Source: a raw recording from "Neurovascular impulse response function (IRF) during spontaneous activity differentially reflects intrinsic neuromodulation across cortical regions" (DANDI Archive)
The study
The authors use widefield imaging in awake, head-fixed mice to relate spontaneous population calcium activity to haemoglobin changes and to release of norepinephrine or acetylcholine, with pupil, whisking and body movement tracking arousal.

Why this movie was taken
It is one resting-state recording of many, not chosen for what it shows, so it may be uneventful. Male Thy1-jRGECO1a mouse, no stimulus or drug stated; windows over both hemispheres, anterior up (picture may be rotated or mirrored). Left: neuronal calcium (jRGECO1a). Middle: acetylcholine (GRAB-ACh). Right: total haemoglobin (blood volume; dilating vessels brighten). All show the same field as change from each pixel's clip median; brighter is more. Black is outside the exposed cortex. 181 frames, 0-54 s, about 0.3 s apart, from a 600 s recording; middle and right have every second frame interpolated. Smoothed; single cells are not resolved. Fluorescence was corrected for haemoglobin absorption, but vessel artefacts can remain; motion and bleaching were not corrected here. No scale bar. Pupil (median 54% of eye diameter) was 60-64% at about 16-22 s and mostly 45-57% otherwise; whisking was slightly higher at about 12-20 s.

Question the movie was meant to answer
How do spontaneous calcium, acetylcholine and blood volume vary over space and time, and does the relation between neuronal activity and blood volume depend on neuromodulation?

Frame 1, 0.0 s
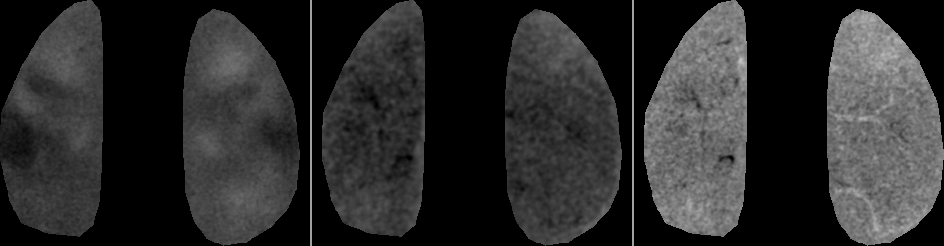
The dorsal cortex of an awake, resting mouse couples three processes here. Thy1-expressing excitatory neurons, mostly pyramidal cells, carry jRGECO1a, so the calcium signal reports their pooled spiking and depolarisation, including that of their dendrites and axons. Basal forebrain axons release acetylcholine, read by GRAB-ACh, and this release generally rises with arousal. Pial arteries and parenchymal arterioles set the blood volume. In other work, local activity dilates them within about a second or two, through neurons, interneurons and astrocytes, while norepinephrine constricts them. The experiment asks whether that neurovascular link changes with neuromodulatory state.

At the start, the cortex is active in a patchy, roughly bilateral pattern. Calcium is above its surroundings in anterior-medial patches and lowest in mid-lateral cortex, probably somatosensory, on both sides; callosal and shared thalamic input probably account for the symmetry. Cholinergic tone is low almost everywhere, consistent with modest arousal before the later pupil dilation. Blood volume is more uniform and does not copy the calcium map. In one hemisphere, two surface vessels hold more blood than their clip median. One runs straight in from the midline before branching, as a draining vein would, so fuller veins are at least as likely as dilated pial arteries, and slight motion could add to the contrast. A single frame cannot reveal the lag between activity and blood volume.

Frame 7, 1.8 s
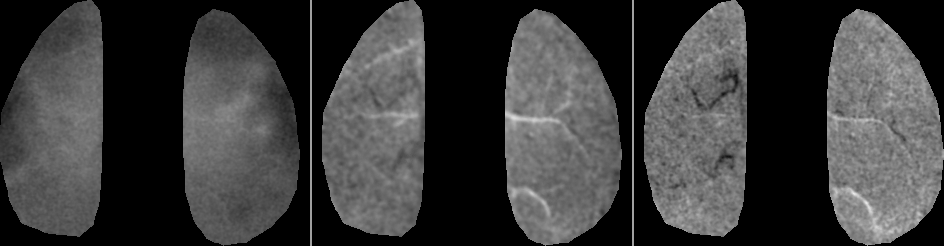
Cortical excitatory populations are taking turns being active within fractions of a second, while acetylcholine rises more slowly and broadly. Calcium is high in anterolateral cortex at 0.3 s. Part of mid-lateral cortex, initially the quietest area, is briefly active at 1.2 s in one hemisphere. By 1.8 s medial and central cortex is raised on both sides, with anterior and far-lateral cortex low. Such rapid turnover fits recurrent thalamocortical and corticocortical activity, but sampling every 0.3 s is too coarse to establish travelling waves.

GRAB-ACh climbs by about 3% across both hemispheres without copying the calcium patches, suggesting diffuse release by basal forebrain axons well before the main pupil dilation. Tissue blood volume rises with it, by 0.7-1 uM up to 1.2 s, so overcorrected haemoglobin could inflate that part. Blood volume then falls at 1.8 s while GRAB-ACh keeps rising, and this last step is harder to explain by blood. The bright vessels in the GRAB-ACh signal are probably residual haemodynamics or motion, not local release. Branches of the large vessel darken in blood volume while its trunk stays bright, which uniform filling or emptying would not produce, so motion probably contributes.

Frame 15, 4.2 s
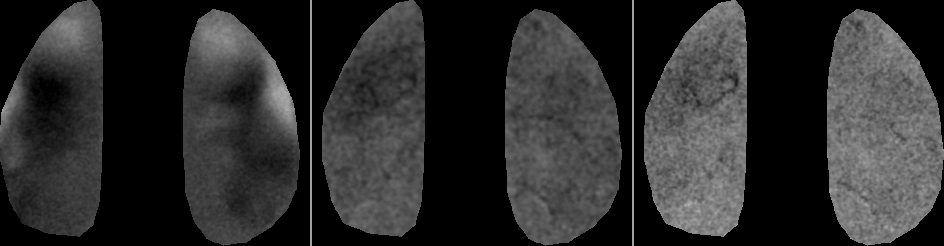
Excitatory activity swings from the medial cortex to its anterior and lateral edges within about two seconds, and blood volume follows each swing weakly. At 2.1-2.4 s a large calcium patch, probably medial sensorimotor cortex, peaks in both hemispheres; by 2.7 s it has broken into smaller, weaker foci. Calcium then falls broadly, first in anterior and lateral cortex at 3.3 s, and by 3.9-4.2 s the frontal poles and a far-lateral strip are active on both sides around a deep trough. Callosal and shared thalamic drive probably keep the hemispheres matched, while withdrawn excitation or local inhibition could produce the trough.

Blood volume rises by about 0.3 uM by 3.0 s, more where the medial burst was. It then falls by about 0.7 uM by 4.2 s, most over the cortex that went quiet, anteriorly in one hemisphere. Both fit a lagged local response, in both directions. GRAB-ACh falls across both hemispheres after a small second rise near 3.0 s, so release has probably slackened while clearance continues. Because it is low where blood volume is low, haemoglobin overcorrection may exaggerate the local acetylcholine dip. The bright vessels fade from both signals within a second, so motion probably contributed to them.

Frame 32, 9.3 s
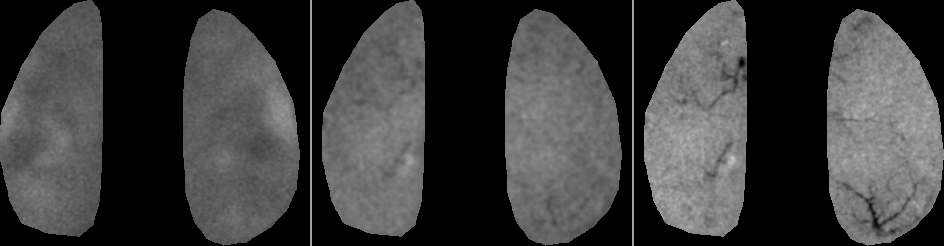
Excitatory activity moves backward through cortex, collapses, and rebounds in a bilateral central burst. The frontal and far-lateral activity fades by 5.1 s, mid-lateral cortex is moderately active at 6.0 s, and calcium is raised across central cortex at 6.3-6.6 s. By 7.5 s anterior cortex falls silent on both sides while posterior-lateral patches, probably somatosensory, stay active. These too fade by 8.4 s. Then at 8.7-9.0 s central cortex on both sides fires together, by up to about 5%, the strongest activity of this stretch, and by 9.3 s it has weakened to a broad rise that is highest far-laterally. The order suggests activity passing between connected areas, though separate thalamic inputs could also produce it.

GRAB-ACh stays low until about 6.0 s, rises across both hemispheres by 7.5 s, dips, then rises again just after the burst. The rise is probably diffuse release, but blood volume also increases at 6.6-7.5 s, so overcorrection may contribute; blood volume changes less during the dip. Some pial vessels stay bright from about 6.6 or 7.5 to 8.4 s, long enough for brief dilation or venous filling. Paired dark and bright edges at 9.3 s instead suggest motion.

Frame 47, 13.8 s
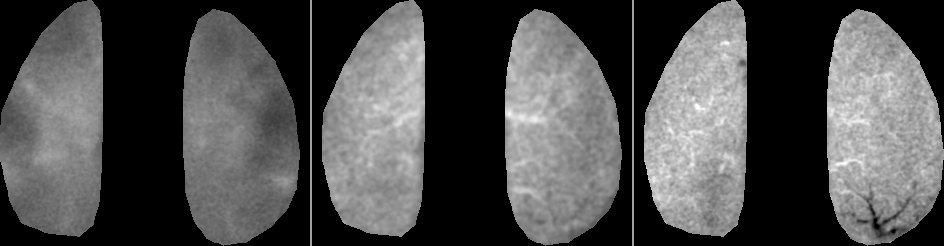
Cortical excitatory activity sinks to a trough and then rebounds, and blood volume follows the rebound about a second later. Far-lateral patches dominate calcium at 10.2 s. By 11.4 s one hemisphere keeps anterior-medial and lateral activity while the other is quieter, so the usual symmetry loosens. Calcium is low almost everywhere but a few lateral foci at 12.3 s. At 12.6-12.9 s it jumps across both hemispheres, with a strong posterior far-lateral focus of up to about 7.6% in one, probably whisker or other somatosensory cortex, as whisking picks up. By 13.8 s a second, smaller rise occupies medial and central cortex on both sides while far-lateral cortex is low.

GRAB-ACh falls anteriorly with blood volume at 11.4 s, so that dip is ambiguous, but it stays low at 12.0-12.6 s while blood volume partly recovers, favouring reduced release. Its broad rise by 13.8 s fits basal forebrain recruitment ahead of pupil dilation, though haemodynamics may contribute. Blood volume also peaks at 13.8 s. This is about 0.9 s after the 12.9 s upswing, a plausible neurovascular delay, but the rise is diffuse and spares the posterior far-lateral focus no less than its surroundings. Posterior vessels flip from bright to very dark within about two seconds, more like motion or venous emptying than arterial tone.

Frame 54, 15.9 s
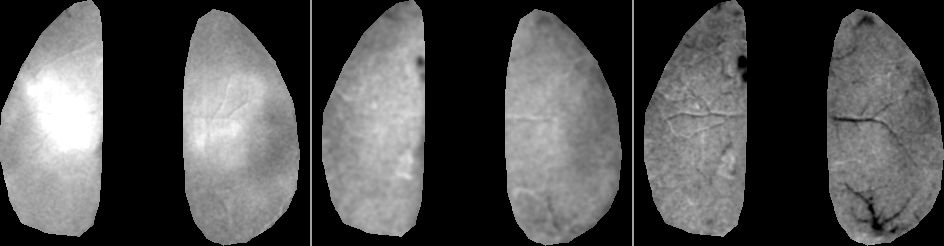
The cortex shifts from modest fluctuations into its strongest excitatory burst so far, just as the pupil dilates and whisking is slightly raised. Calcium sinks broadly by 14.4 s, rises briefly at 14.7-15.0 s and drops again. By 15.6 s central and medial cortex is active on both sides, and by 15.9 s one hemisphere surges to the top of the display range while the other stays moderate and its far-lateral cortex remains low. The burst probably reflects sensorimotor recruitment with a movement or arousal shift; vessel outlines in the calcium signal fit accompanying brain motion.

GRAB-ACh stays about 3% above its median across both hemispheres without copying this burst. Blood volume meanwhile falls, below its median in anterior cortex but only to near it centrally, so haemoglobin overcorrection is an unlikely cause of the cholinergic rise. The fall begins before the surge, while anterior calcium is above its median; noradrenergic constriction could contribute, but norepinephrine is not measured here. Any local dilation evoked by the burst would still be to come. The transverse vessel running in from the midline darkens in one hemisphere, as large draining veins do early in movement in other mice (PMC11931294), but its opposite contrast in the other hemisphere leaves motion a strong alternative.

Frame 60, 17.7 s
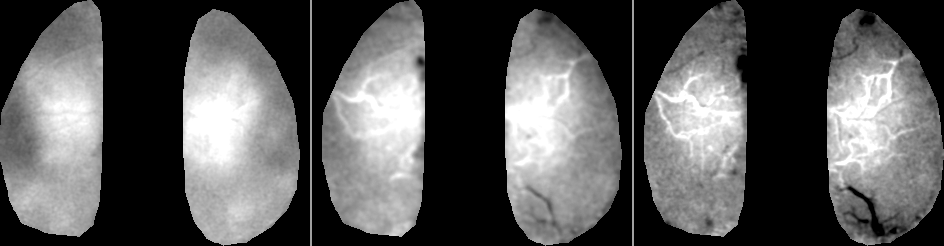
The excitatory burst recruits both hemispheres and is followed by the clearest functional hyperaemia so far, surrounded by cortex that loses blood. Calcium stays very high in central-medial cortex on the first side while the opposite side catches up by 16.5 s, plausibly through callosal or shared thalamic drive. It then falls on both sides by 17.1 s and partly recovers at 17.7 s, more strongly in the second hemisphere.

From about 16.8 s, branching vessels, probably pial arteries, and the tissue between them gain blood over that same territory, reaching about 2 uM by 17.4 s. This lag of roughly a second, the spatial match and the sustained growth favour activity-evoked arterial dilation over motion. Anterior and, in the second hemisphere, far-lateral cortex instead sit up to 1.3 uM below their medians around 16.2-17.4 s although calcium there is raised. Diversion of flow, noradrenergic constriction or shifting venous volume could oppose dilation there. The posterior vessel fades, then darkens abruptly, so motion remains likely.

GRAB-ACh copies the vessels and central blood-volume rise, where overcorrection probably inflates it. In anterior cortex it stays 2-3% high while blood volume is low, so acetylcholine really is raised with the pupil dilated. Acetylcholine can itself dilate arterioles (PMC13543906) and may add to the hyperaemia.

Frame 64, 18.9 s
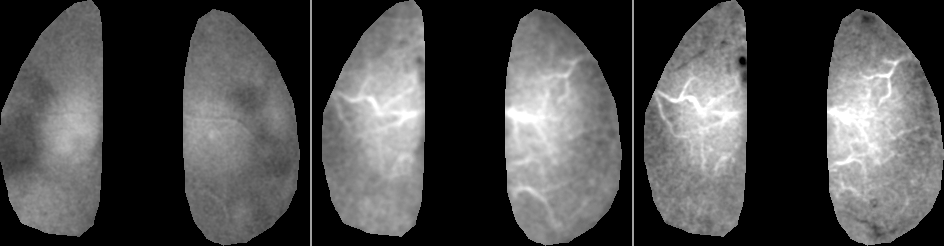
The excitatory burst ends in one last pulse, while the hyperaemia it probably evoked outlasts it. Calcium drops in the second hemisphere at 18.0 s as the first stays high. Central-medial cortex then peaks again on both sides at 18.3 s, and activity falls steeply by 18.6-18.9 s, leaving a medial remnant in the first hemisphere and lateral troughs on both sides. Withdrawn sensorimotor drive or recruited inhibition could end the burst.

Central blood volume peaks near 18.0 s, 3-4 uM above its median, and recedes only slowly, with pial branches and tissue still well filled at 18.9 s. Slow arteriolar relaxation and recovery would effectively smooth the rapid calcium pulses, and astrocytes can prolong dilation when activity is sustained, though this was shown for much longer stimuli (PMC9780254). Any response to the last pulse may still be developing. Anterior cortex only regains its median.

GRAB-ACh over the burst rises and fades with this blood-volume pattern, vessels included. Outside it, in anterior cortex, it is still about 3% high at 18.6 s with blood volume near its median, so acetylcholine stays raised through the burst while the pupil remains dilated. The posterior vessel loses its darkness, and shows paired edges, between 17.4 and 18.6 s, fitting motion there.

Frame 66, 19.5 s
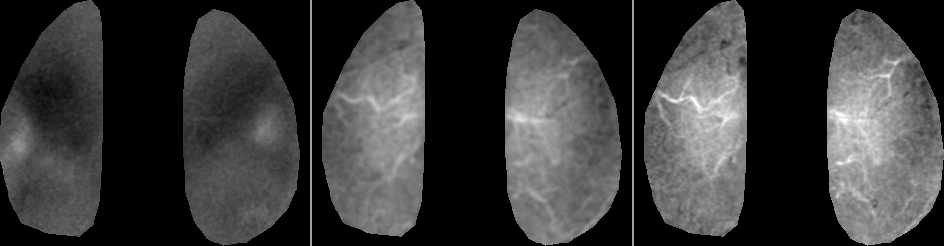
Excitatory activity changes places: the sensorimotor territory that carried the burst falls silent while lateral cortex, in a trough moments earlier, switches on. Central-medial calcium fades by 19.2 s and is well below its clip median by 19.5 s, with the deepest trough in anterior-central cortex on both sides. This undershoot suggests withdrawn drive, recruited inhibition or post-burst hyperpolarisation. A far-lateral patch lights up first in one hemisphere, with a matching focus in the other by 19.5 s. These are probably whisker or other lateral somatosensory areas; re-afferent input is possible because whisking is still slightly raised.

Blood volume recedes but stays raised centrally over the now-quiet neurons, so the hyperaemia reflects earlier activity. No second rise follows the 18.3 s pulse after about a second; its contribution may merely slow the decline. The lateral foci have no clear vascular response yet, as expected so soon. GRAB-ACh fades with blood volume over the burst territory, vessels included. In anterior-medial cortex it also drops by about 2% between 18.6 and 19.2 s while blood volume there barely changes, so acetylcholine release is probably subsiding as the burst ends.

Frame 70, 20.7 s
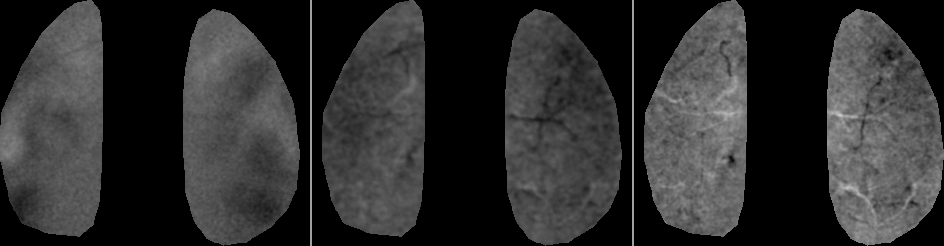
Excitatory cortex climbs out of its post-burst silence from front to back while the hyperaemia drains away. The far-lateral foci collapse by 19.8 s, and posterior-lateral cortex, possibly visual, drops on both sides. Anterior-medial calcium recovers by 20.1 s while the central-lateral trough persists, easing only by 20.7 s, when far-lateral cortex reactivates, more strongly in the first hemisphere. Returning thalamocortical drive or fading inhibition could explain this uneven recovery.

Central blood volume returns near its clip median by about 20.4 s, roughly two seconds after the last pulse, as dilated arterioles presumably relax. It keeps falling, and by 20.7 s a lengthwise branching vessel in the second hemisphere starts to darken with its surrounding tissue, so active constriction may be joining simple relaxation. No local rise follows the lateral foci after more than a second; they may have been too brief, or masked by the general decline.

GRAB-ACh falls below its median across both hemispheres by 20.7 s. In anterior-medial cortex it drops steadily after 19.8 s while blood volume changes far less, so reduced release is probable even though the pupil remains dilated. The transverse vessel is dark in GRAB-ACh but bright in blood volume, so residual haemodynamics or motion still affect the vessels.

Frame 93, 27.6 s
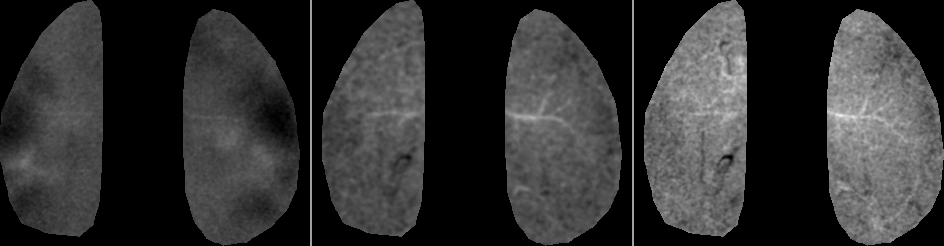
Excitatory activity resumes its alternation between central and lateral cortex while blood volume undershoots and rebounds twice. Far-lateral calcium patches are active at 21.9 s. Central cortex bursts at 23.7 s, more strongly in the first hemisphere, and matched anterolateral foci follow at 24.3-24.6 s. At 25.2 s the first hemisphere's anterior-central cortex falls deeply silent while the other stays moderate, so whatever withdrew excitation acted unequally. A stronger central burst fills both sides at 26.1 s; by 27.6 s lateral troughs flank small posterior-lateral foci.

Blood volume is lowest at 21.6-22.2 s, most in the second hemisphere, where a lengthwise branching tree darkens for over a second, then recovers by 22.8 s without a comparable calcium burst. Delayed constriction followed by relaxation, or slow vasomotion, could explain this; norepinephrine may contribute. It dips again at 25.8 s, then rises by about 2 uM in both hemispheres by 27.0 s, about a second after the 26.1 s burst and somewhat more over the same central cortex. This suggests evoked dilation on top of a general rebound; it is largely gone by 27.6 s.

GRAB-ACh follows both dips, leaving release ambiguous. It stays low at 26.4 s as blood begins to refill, so some reduced release is possible as the pupil narrows.

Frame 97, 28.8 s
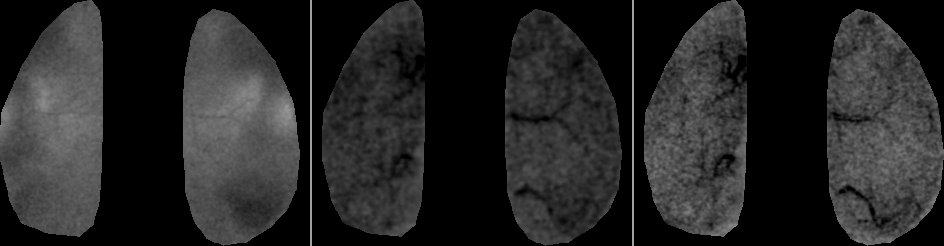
Lateral excitatory cortex switches from silence to brief bursts on alternate sides, before activity spreads more generally. The lateral trough reaches into anterior-central cortex at 27.9 s, deepest in the second hemisphere. A far-lateral patch fires in the first hemisphere at 28.2 s, then in the second at 28.5 s, as the first weakens. The second patch lies farther forward, so this need not be homotopic callosal relay; separate thalamic inputs, possibly somatosensory, could explain it. By 28.8 s calcium is raised broadly, with anterior-lateral foci on both sides and one posterior-lateral trough.

GRAB-ACh and blood volume fall together across both hemispheres from 27.6 to 28.8 s, by about 1.8% and 1.4 uM, with a shared vessel pattern. They are sampled too sparsely for one to be shown to lead, so reduced release cannot be separated from residual haemodynamics. The fall follows the broad quiet spell of the previous second or so, and withdrawn activity, vasomotion or constriction could each lower blood volume. The transverse vessel fades, then turns dark by 28.8 s; constriction is possible, but motion could also contribute. Any dilation evoked by these bursts would still be developing.

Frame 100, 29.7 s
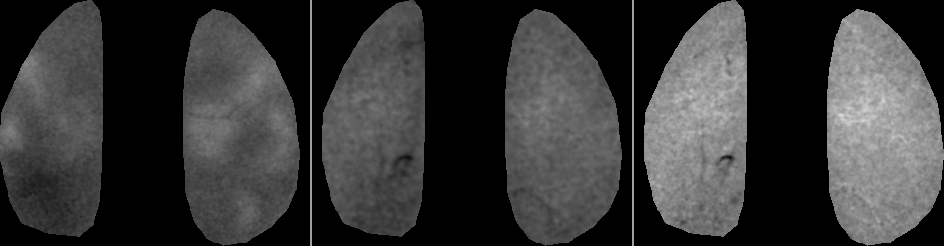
Excitatory activity becomes lopsided: one hemisphere produces a brief multi-area burst while the other falls quiet posteriorly. The side with the posterior-lateral trough at 28.8 s loses it by 29.1 s as a medial-central patch switches on. By 29.4 s that patch, far-lateral cortex and a small posterior focus, possibly visual, are active together, then all weaken by 29.7 s. This suggests shared thalamic drive or linkage between distant areas. The opposite hemisphere loses its anterolateral focus after 29.1 s, and its posterior-lateral trough deepens, so callosal coupling does not enforce matching activity.

Blood volume rises sharply across both hemispheres by 29.4 s, too early and widespread to be a response to this burst. Delayed dilation after the broad 28.8 s activity, vasomotion or motion could contribute. The transverse vessel's reversal within 0.6 s makes the constriction considered at 28.8 s less likely. GRAB-ACh recovers in parallel, although that vessel stays dark there at 29.4 s, so release and residual haemodynamics cannot be separated.

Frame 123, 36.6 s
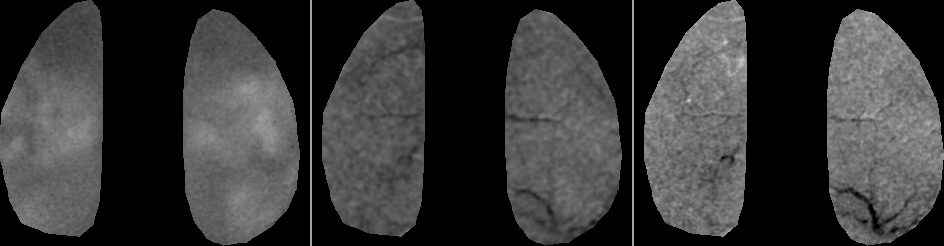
Excitatory activity becomes bilaterally matched again, alternates between lateral and central cortex, and evokes a second mapped rise in blood volume. Far-lateral strips are active on both sides at 30.6 s. The hemisphere that burst at 29.4 s keeps posterior-lateral foci at 30.9 s, while the other is suppressed mid-laterally; by 32.1 s both share posterior-lateral foci and troughs. At 33.3-33.6 s central cortex bursts on both sides by about 5-7%, and by 34.2 s only anterolateral foci remain. Anterior-lateral cortex then falls silent bilaterally at 35.4 s before central cortex recovers broadly at 36.6 s. Shared thalamic or callosal drive probably restores the symmetry.

Blood volume rises by about 1.4 uM between 33.0 and 34.2 s, more over the central burst territory, within a second of it. That favours evoked dilation, with the pupil small, although a diffuse part remains that vasomotion could supply. GRAB-ACh falls from 30.0 to 31.8 s, while tissue blood volume changes little after 30.9 s; this later part favours reduced release, consistent with the smaller pupil. Both rise at 34.2 s, vessels included, so renewed release is uncertain. Posterior vessels darken abruptly at 36.6 s with little tissue loss, favouring motion over constriction; any response to the new central activity is still pending.

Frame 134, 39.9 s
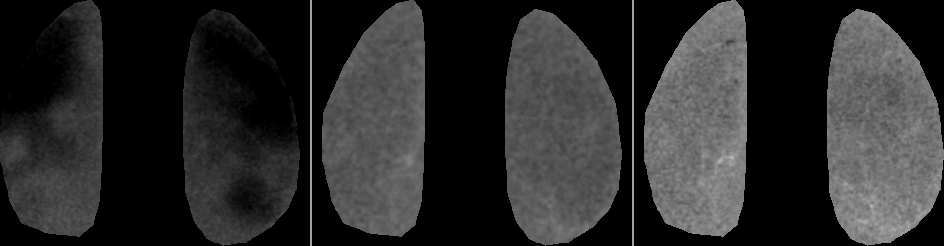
Excitatory cortex moves from lateral activity through a general upswing into a deep anterior-lateral silence. Central calcium fades by 37.2 s, leaving lateral strips active on both sides; by 37.8 s mid-lateral troughs separate anterolateral from posterior-lateral foci. Calcium rises broadly at 38.4-38.7 s, contracts to lateral foci by 39.3 s, then collapses by 39.9 s, to about 5% below its median anterolaterally on both sides. The matched silence suggests shared loss of thalamocortical drive or recruited inhibition.

Blood volume rises diffusely at 37.2 s but soon falls, so the 36.6 s activity evokes no clear mapped hyperaemia. By 38.4 s tissue and central pial branches lose blood signal, largely recovering by 39.0-39.3 s. Brief constriction is possible, but motion probably contributes to such fast vessel changes. Incomplete haemoglobin correction may inflate the simultaneous calcium upswing, yet calcium stays high as blood volume partly recovers. At 39.9 s blood volume has barely changed, as expected if it lags activity; any vascular response to the silence is still to come. GRAB-ACh follows the blood-volume rise, dip and recovery, leaving acetylcholine release unresolved.

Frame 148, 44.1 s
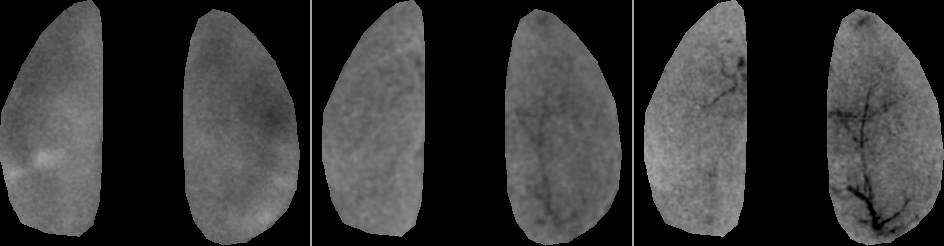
Blood volume dips over the silenced anterior cortex, excitatory activity returns and passes among lateral areas, and a vessel tree in one hemisphere then loses blood. By 40.2-40.8 s blood volume falls by about 0.8 uM, mostly over the anterior and central cortex that had just gone quiet, so withdrawn excitation lowers blood volume within a second. Central calcium returns only by 41.1 s. Far-lateral foci light up bilaterally at 41.4 s, activity occupies anterolateral cortex on both sides at 42.0 s, and a strong posterior far-lateral focus, probably somatosensory, with a faint counterpart, lasts from 42.6 to 43.2 s. After a lull at 43.5 s, calcium rises broadly. Thalamic inputs or local recurrence could give this sequence.

Blood volume recovers diffusely by 41.4-42.0 s. From about 43.2 s the lengthwise tree that darkened at 21-22 s, opposite the strong focus, loses blood again, deepest at 43.8 s, with milder tissue loss; by 44.1 s posterior vessels and a medial branch on the other side are dark too. The single-polarity recurrence favours constriction, by norepinephrine or vasomotion, over motion.

GRAB-ACh bottoms at 40.8 s with blood volume, so that dip is ambiguous. By 44.1 s it is rising in tissue while blood volume falls, favouring release; its vessel pattern is probably haemodynamic.

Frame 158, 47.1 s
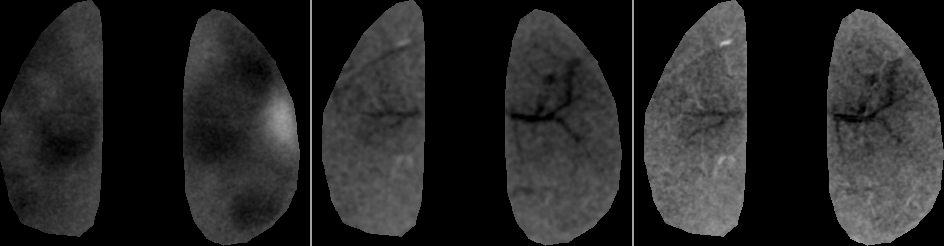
Excitatory cortex falls from a broad upswing into deep silence, from which one far-lateral population bursts alone. Calcium is raised over most of both hemispheres at 44.7-45.0 s, declines by 45.6-46.2 s, and collapses anteriorly on both sides at 46.5 s while lateral foci emerge. By 47.1 s a strong far-lateral focus, probably somatosensory, lies opposite the hemisphere that had the 42.6 s burst, where lateral activity has faded. Unequal thalamic input or local recurrence, with surrounding inhibition, could produce this lopsided contrast.

Tissue blood volume rises by 45.6 s, about a second after the upswing, compatible with evoked dilation but diffuse, and falls again through 47.1 s as activity is withdrawn. The vessels now follow different courses. The lengthwise tree has refilled by 45.6 s, the posterior vessel's darkness vanishes abruptly between 45.0 and 45.6 s, and a transverse vessel running in from the midline with its branches grows darker instead. One constricting tree cannot explain all three; motion fits the posterior vessel, and a draining vein the transverse one. The new focus has no clear hyperaemia yet.

GRAB-ACh climbs to about 1-2% by 45.0-45.6 s, beginning while blood volume is flat or falling, which favours real release with the upswing. It then falls broadly by 46.5-47.1 s together with blood volume, so the size of any reduction is uncertain.

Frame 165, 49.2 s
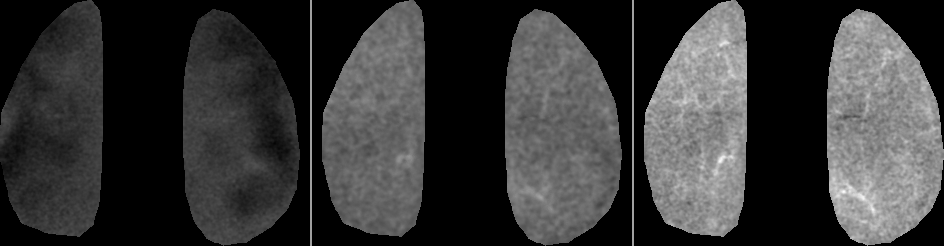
Excitatory bursts jump between hemispheres and die within a frame or two, while blood refills the cortex. The far-lateral burst stops by 47.4 s as a weaker focus fires on the opposite side. Posterior-lateral activity appears around 48.0-48.6 s in the hemisphere of the 47.1 s burst, while anterior-lateral cortex falls deeply silent on both sides by 48.6 s. At 48.9 s the opposite far-lateral focus, on the side of the 42.6 s burst, fires strongly and alone, then fades. Alternating thalamic drive or brief local recurrence, cut short by inhibition, could produce this.

Blood volume bottoms at 47.4 s, then tissue refills by about 2 uM through 48.6 s. The transverse vessel and its branches lag, staying darker than their surroundings until after 48.6 s, as slow venous refilling might, though motion remains possible. Far-lateral tissue nears its median by 48.0 s while central cortex is still about 1 uM below. Both sides had just fired far-laterally, so local evoked dilation is possible, but a rebound that starts laterally would look the same.

GRAB-ACh falls further through 48.0 s while blood volume recovers, favouring reduced release, although dark vessels show residual haemodynamics. Its later broad rise during hyperaemia is ambiguous.

